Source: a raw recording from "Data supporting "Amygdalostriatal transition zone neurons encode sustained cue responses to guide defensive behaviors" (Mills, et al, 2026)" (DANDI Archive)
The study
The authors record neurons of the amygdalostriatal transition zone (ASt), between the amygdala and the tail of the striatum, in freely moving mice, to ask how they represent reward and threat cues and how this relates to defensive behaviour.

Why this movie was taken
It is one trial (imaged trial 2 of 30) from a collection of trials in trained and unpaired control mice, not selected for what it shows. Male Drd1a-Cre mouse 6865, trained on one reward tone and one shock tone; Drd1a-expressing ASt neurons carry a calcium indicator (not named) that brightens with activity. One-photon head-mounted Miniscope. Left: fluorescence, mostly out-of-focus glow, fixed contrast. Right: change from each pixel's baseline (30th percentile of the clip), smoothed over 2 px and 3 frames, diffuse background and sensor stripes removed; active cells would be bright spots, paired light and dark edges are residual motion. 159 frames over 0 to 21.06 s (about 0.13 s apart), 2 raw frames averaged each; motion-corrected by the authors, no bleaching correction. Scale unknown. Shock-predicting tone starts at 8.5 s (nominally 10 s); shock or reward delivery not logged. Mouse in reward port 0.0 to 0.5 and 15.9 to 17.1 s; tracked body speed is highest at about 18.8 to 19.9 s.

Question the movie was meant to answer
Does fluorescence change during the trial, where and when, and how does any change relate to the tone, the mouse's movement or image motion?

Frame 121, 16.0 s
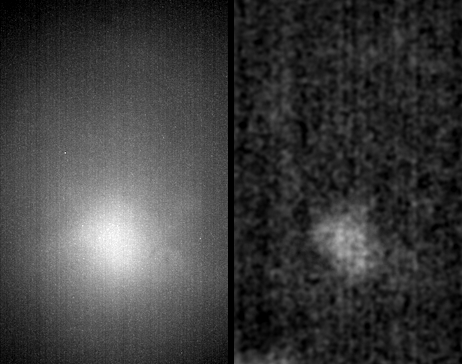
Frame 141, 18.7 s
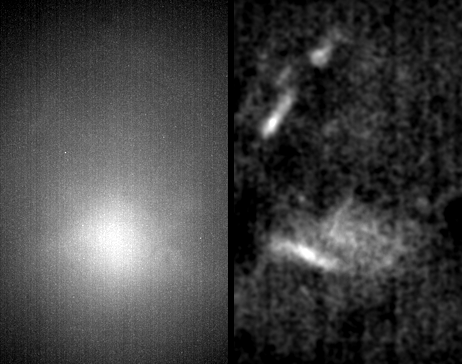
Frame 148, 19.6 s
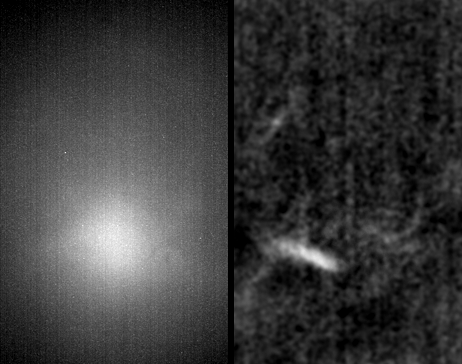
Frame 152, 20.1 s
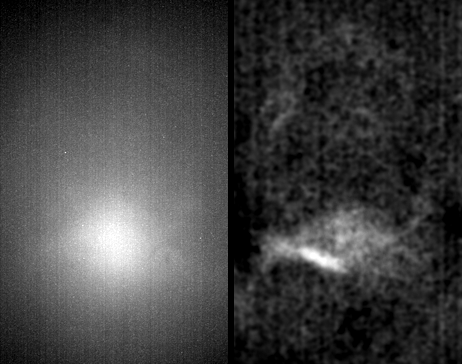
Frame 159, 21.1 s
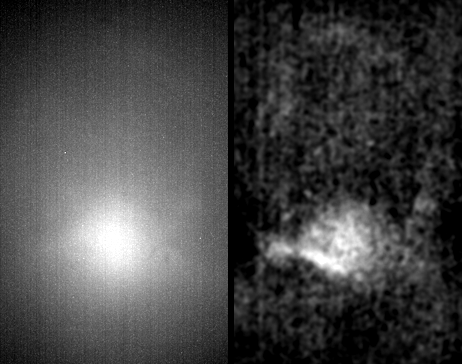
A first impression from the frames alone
One-frame onset of a distant streak and cell-like spot at the shock tone's nominal end, with different decays. Seen: neither is present at 18.0 s. Both are strong at 18.5 s; the spot is gone by 19.2 s, while the streak is still visible and fades to a faint line by 19.6 to 19.7 s. The background puts nominal tone end at 18.5 s. Known: fast onset with slower decay is the usual shape of a calcium transient, and some D1R neurons in neighbouring ventral tail striatum respond to footshock (cited in the notes). Inference: this is the best candidate for an outcome-evoked response in the trial, but a startle-driven focus change or deformation coincides with it and shock delivery is not logged.

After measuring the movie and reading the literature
Cell-like flash at the shock tone's end
In one trial of one mouse, a small round spot and a nearby streak in a deep brain area lit up within about a seventh of a second when a foot shock was due and faded over about a second; the spot is probably a nerve cell responding to the shock or to the startle, a kind of response the authors already report.

The cause cannot be tested here: shock delivery is not logged, this mouse contributes one trial, and there is no calcium-independent channel. What follows is one event in one mouse.

Far from the bright glow, a round spot and an oblique streak brighten together at 18.53 s, when the shock tone nominally ends. The spot goes from 0.4% to 2.9% above baseline in one frame and the streak from 0.7% to 3.0%. A search blind to place and time picks this as the clip's largest local brightening. The claim of different decays fails: 0.48 and 0.56 s, with a difference interval that includes zero. The streak had a small precursor at 17.3 s. The near streak is the different one: it was already raised, and it lasts seconds.

Processing is unlikely to have produced it. The traces come from fluorescence without the display panel's baseline, background or 3-frame steps; only pairs of raw frames are averaged, which blurs onset by about 0.13 s. The clip is an excerpt, so habitual behaviour of these cells is unknown.

Sideways motion fits poorly: the signal is almost purely positive, and about 4 px of shift would be needed, with dark partners, against about 0.6 px or less at a distant landmark. Focus change is harder to dismiss. The landmark's contrast drops about 4% at the same frame, and the near streak follows that contrast even outside the event (r -0.49). But the contrast stays low after the spot has gone, and the spot does not follow it (r 0.00). I therefore put calcium at about 75% for the spot and 60% for the streak.

Other mice give mixed support. With one uniform measure, 2 of 3 trained mice, this one included, have their largest local brightening within 0.3 s of tone end, and 0 of 2 alignable unpaired mice do. K035 does not: its cells peak at other times, one during movement before tone end, and only its whole field steps up. Unpaired mice show comparably sharp transients (z 11-13) with no tone end, so such flashes also arise otherwise. These are different animals and cannot identify this spot.

The source Methods say the shock co-terminated with the tone, and the Results say subsets of Drd1a+ ASt neurons respond to unpredicted shock. Neighbouring D1R striatal neurons respond to footshock and to movement onset, so shock and startle remain unseparated. What is left as new is a single example.

Verdict: a real brightening, probably calcium in the spot, less surely in the streak; its timing suggests shock or startle, untested. Low novelty.

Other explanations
1) Lateral motion, about 5%: a 2-px injected diagonal shift gives paired +1.8/-2.8% at the spot and +2.1/-1.9% at the streak; about 4 px would be needed. The ring shift at frames 140-150 reads at most 0.31 px, about 0.6 px after the estimator's roughly twofold under-reading. One distant patch only, so local deformation is not excluded.
2) Focus change or local deformation, about 20% spot, 35% streak. For: movement, collinear segments, streak precursor, ring contrast drop at frame 140, and the near streak's correlation with ring contrast outside the event (r -0.49; streak -0.11; spot 0.00). Against: ring contrast stays low to the clip's end while the spot is gone by about 19.5 s; no dark partner; earlier brightness jitter evokes no spot. Not settled.
3) Calcium real but driven by movement onset or arousal: not separable; D1R ventral tail striatum cells respond to movement onset.
4) Tone offset: no local onset in 2 of 2 controls, but n=2 and their tone is not predictive.
5) A spontaneous transient coinciding by chance: for each clip, about 5 of 154 frames lie within 0.3 s of tone end (about 3%), and 2 of 3 trained clips have their largest onset there; the window was chosen after seeing the event, and spontaneous transients this large occur in controls.
6) Electrical pickup or light flash: unlikely, local and outlasting a 0.1 s shock.
7) Processing: see full report; the change panel's smoothing explains its faint frame-139 image only in part.
Streak shape: 78-79 degrees from the radius about image centre for two streaks but 44 degrees for the spot; lens centre unknown. Off-axis smear is only a lead.

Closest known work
Nearest: PMC13592531 (opened in part): same dataset, area and indicator; Drd1a+ ASt subsets respond to unpredicted shock. What is left as new: only a single example at a predicted (unlogged) shock.
PMC9897731 (opened in part): 45/163 D1R+ ventral tail striatum neurons (GCaMP6m, miniscope) responded to 1 s footshocks, subpopulations to movement onset. Same class and method in neighbouring tissue; differs in area, shock length and indicator.
PMC12048154 (opened in part): long GRIN lenses show strong astigmatism off axis, in two-photon imaging; analogy only for streak shape.
PMC7318612 (not opened; search abstract): behaviour-linked z-motion artefacts in two-photon imaging; supports the focus rival in principle.

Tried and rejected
Whole-field registration: dominated by fixed pattern and glow, not evidence on tissue motion. Hot pixel never moved in 159 frames: says nothing on uncorrected motion. Max/min index across movies: edge and motion features dominate it; replaced by the step search. Global step at tone end: positive in 6915 and K035 but not in this movie, so dropped as support for this event. Fits from frames 140-142 gave tau 0.29-0.57 s depending on start. All shapes tangential to lens: not met by the spot. Speed bins: 1.053 or 1.1 s bins place the peak at 17.9-19.0 or 18.8-19.9 s, so movement and brightening were not ordered.
My first filing said 2 of 2 other trained mice repeat it; that mixed two measures, and the uniform test gives 1 of 2.

